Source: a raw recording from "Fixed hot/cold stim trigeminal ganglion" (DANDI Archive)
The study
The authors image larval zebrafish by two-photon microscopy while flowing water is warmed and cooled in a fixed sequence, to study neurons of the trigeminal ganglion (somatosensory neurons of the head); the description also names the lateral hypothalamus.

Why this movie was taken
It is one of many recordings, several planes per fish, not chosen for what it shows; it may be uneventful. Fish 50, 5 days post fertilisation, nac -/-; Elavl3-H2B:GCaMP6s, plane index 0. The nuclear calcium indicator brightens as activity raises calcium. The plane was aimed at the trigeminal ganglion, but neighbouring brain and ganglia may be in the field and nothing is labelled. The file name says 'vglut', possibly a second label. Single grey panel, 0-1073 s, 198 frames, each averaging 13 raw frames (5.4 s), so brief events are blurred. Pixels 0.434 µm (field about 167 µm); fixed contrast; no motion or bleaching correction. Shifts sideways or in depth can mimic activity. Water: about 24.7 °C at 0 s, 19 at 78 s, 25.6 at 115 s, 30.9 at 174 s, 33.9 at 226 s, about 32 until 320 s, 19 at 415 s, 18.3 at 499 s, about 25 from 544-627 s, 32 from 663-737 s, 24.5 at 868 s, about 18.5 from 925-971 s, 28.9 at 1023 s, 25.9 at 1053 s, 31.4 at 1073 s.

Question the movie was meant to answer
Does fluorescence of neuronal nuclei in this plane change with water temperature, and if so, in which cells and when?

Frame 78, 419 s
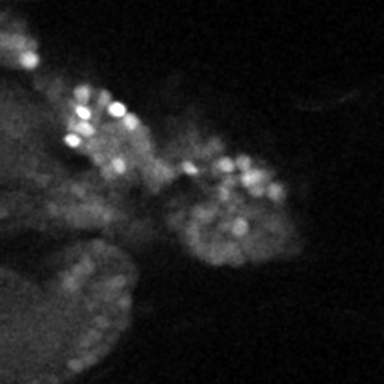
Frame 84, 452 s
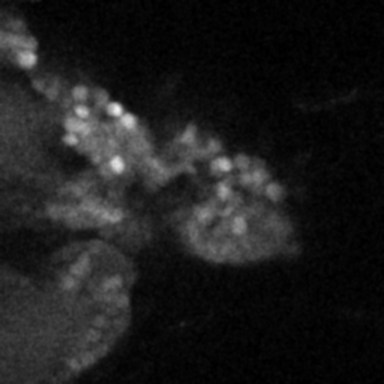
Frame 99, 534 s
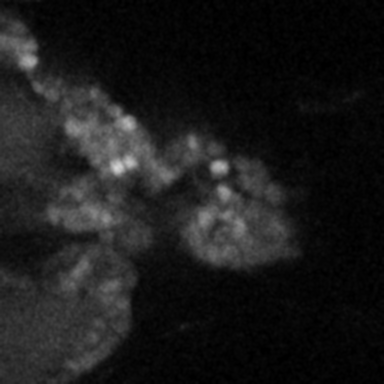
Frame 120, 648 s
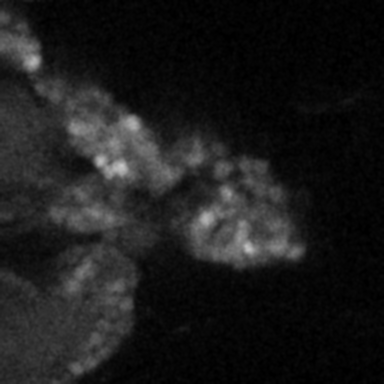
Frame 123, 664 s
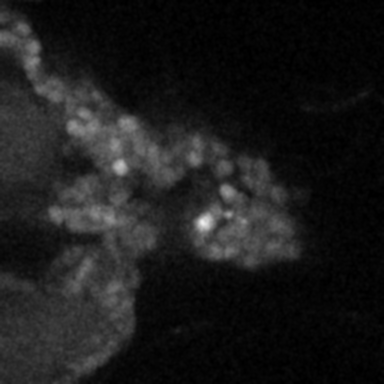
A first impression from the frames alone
A presumed brain nucleus at the field edge flashes late in two separate coolings, apparently at the same site. Seen: a compact bright nucleus is present at the field edge at 398 s and again at 915 s. Judged by eye against the strip's constitutively bright inner nucleus, the two sites coincide within a few micrometres. It is absent at 419 and 948 s although the inner nucleus sits in nearly the same place, so a sideways shift is a poor explanation. Both flashes fall late in a cooling, near 19-22 °C. The notes recorded only the first. Inference: this could be a central neuron receiving cold input, which would extend the response beyond the ganglion. Two events at a cropped edge is thin evidence, and a faint spot near the same place at 1073 s, in warm water, weakens cold specificity.

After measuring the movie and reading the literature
Presumed brain cells fire as water turns cold
In two of three young zebrafish, a few cells in what looks like the brain beside the head's sensory ganglion lit up each time a testable cooling took the water to about 20 °C, but whether they sense cold, drive movement or do something else is untested.

Untested first: no tail recording, no removal of ganglion input, no volume and no anatomical label. So what drives these cells, and even that they are brain neurons, is inference.

The flashes themselves are real. In fish 50 the edge nucleus rises from about 42 to 203 grey levels at 398 s and to 127 at 915 s, over several frames, as water falls from about 21.6 to 18.8 °C: 2 of 2 testable coolings. The first cooling found the site out of field. Two neighbouring nuclei join strongly in the second cooling but only weakly in the third. Dim flickers near 32 °C, up to about a fifth of the main event, mean the edge site is not perfectly cold-specific.

Because these sites were chosen by eye, I selected brain maxima in one long cooling and tested them in the other. In fish 50, 2 of 7 and 2 of 6 repeated; in fish 79, 4 of 10 and 4 of 10. Candidates chosen in the warm hold repeated in 0 of 10 and 0 of 9. Four other movies gave none in eight tests. Thus the effect is present in 2 of 6 movies and 2 of 3 fish, and I claim it for those only. In fish 79, three followed nuclei respond in 3 of 3 coolings.

Could the processing have made this? Averaging 13 raw frames, fixed contrast and 1.2 px smoothing cannot create a flash confined to one nucleus, but they blur onset to 5.4 s and may merge short bursts. The crop cuts the edge cell, altering its size but not its timing. Motion is higher during fish 79's coolings; position-matched frames are nevertheless dark for two of three events, with one poor match for the first, and the cells still fire on plateaus when motion is lowest.

The first reader inferred central neurons receiving cold input. That is possible, not shown. Some ganglion cold cells lead (4, 7 and 7 of 12 in fish 79), others do not. In fish 79 the brain nuclei fire together on the constant-cold plateaus, and 0 of 12 ganglion cells follows them at r above 0.5. That favours something beyond a copy of skin temperature, and cold-triggered movement or arousal would fit equally well. Fish 50 shows no clear plateau bursts.

No source paper was found (ten searches). The nearest opened paper reports a broad calcium surge at 11 °C; sparse recovering cells at 19-22 °C differ. Central thermal responses are known in kind, so this is a modest new instance. Tail tracking with a volume scan centred on the gap would decide most of it.

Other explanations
1. Cold-triggered swimming, struggle or arousal activity: about 30%. For: plateau bursts at constant cold, synchronous among the three fish 79 nuclei (r 0.70-0.92; random brain spots 95th percentile 0.42, 99th 0.75). Against, weakly: displacement uncorrelated with the traces (-0.22 to -0.01). No tail record.
2. Direct temperature sensing, or cold input from cells outside the plane: about 20%. Untested.
3. Non-brain cells against the brain surface: about 15%. The cells line a dark gap; nothing is labelled.
4. Position or depth change: about 5%. For: in fish 79 motion is higher in cooling (0.67-0.93 px per frame) than on plateaus (0.2), and the 65 s event has only one poor match (similarity 0.86). Against: position-matched frames for 403 and 904 s are dark (6 frames each, highest 21 against 78-87), and the nuclei still reach 27-72 on the plateaus when motion is 0.18-0.23.
5. Spontaneous chance: under 5%, given the held-out test.
6. Indicator temperature effect or a cold calcium wave: under 5%; neighbours stay flat and the signal falls while water is still cold.
Rivals 1-3 can overlap with each other and with central activation.

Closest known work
Nearest opened: PMC8996001. Same: cooling with brain calcium imaging in larval zebrafish. Differs: a calcium surge across pretectum and hindbrain on cooling to 11 °C, against sparse cells at 19-22 °C that dim while still cold. What is left as new: which sparse cells beside the ganglion respond to mild cooling, in two fish.
PMC5282529 (opened): noxious heat excites ventral raphe neurons with the same indicator, also without tail movement. Differs: heat, another nucleus.
PMC12633415 (opened at search words): trpa1b trigeminal imaging and heat aversion; no central cold cells in the passages read.
PMC13742151 (not opened; abstract): cold-responsive parabrachial neurons in mouse.
Recalled only, not a test: brain-wide larval zebrafish heat-circuit work (Haesemeyer and colleagues, 2018) with cells excited or suppressed by warming.

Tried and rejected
Withdrawn on checking: a general brain-after-ganglion lag (only 4-7 of 12 ganglion cells lead in fish 79); brain-brain synchrony in fish 50 (0.86-0.94 in a check included the decaying event; on the plateaus proper it is 0.19-0.41); cold entry and exit coded by different cells (nuclei fire on rewarming in 3 of 3 cases repeating at 528 and 997 s in fish 79, but 0 repeat at the same two times in fish 50).
Also against or limiting: fish 79 (216,70) has small peaks outside strong cold (25 at 22 s, 21 at 49 s, 27 at 877 s, 16-20 at 1013-1035 s); one brain maximum passed in fish 79 during warming at 640-668 s; fish 98 has brain maxima on warming and warm hold (1, 2 and 1) and three in the second cooling that do not repeat; fish 50 plane 5 has one at 915 s only.
Rejected: shift as full explanation; the 1073 s spot as an equal event; the first cooling as a counter-example at the edge site.

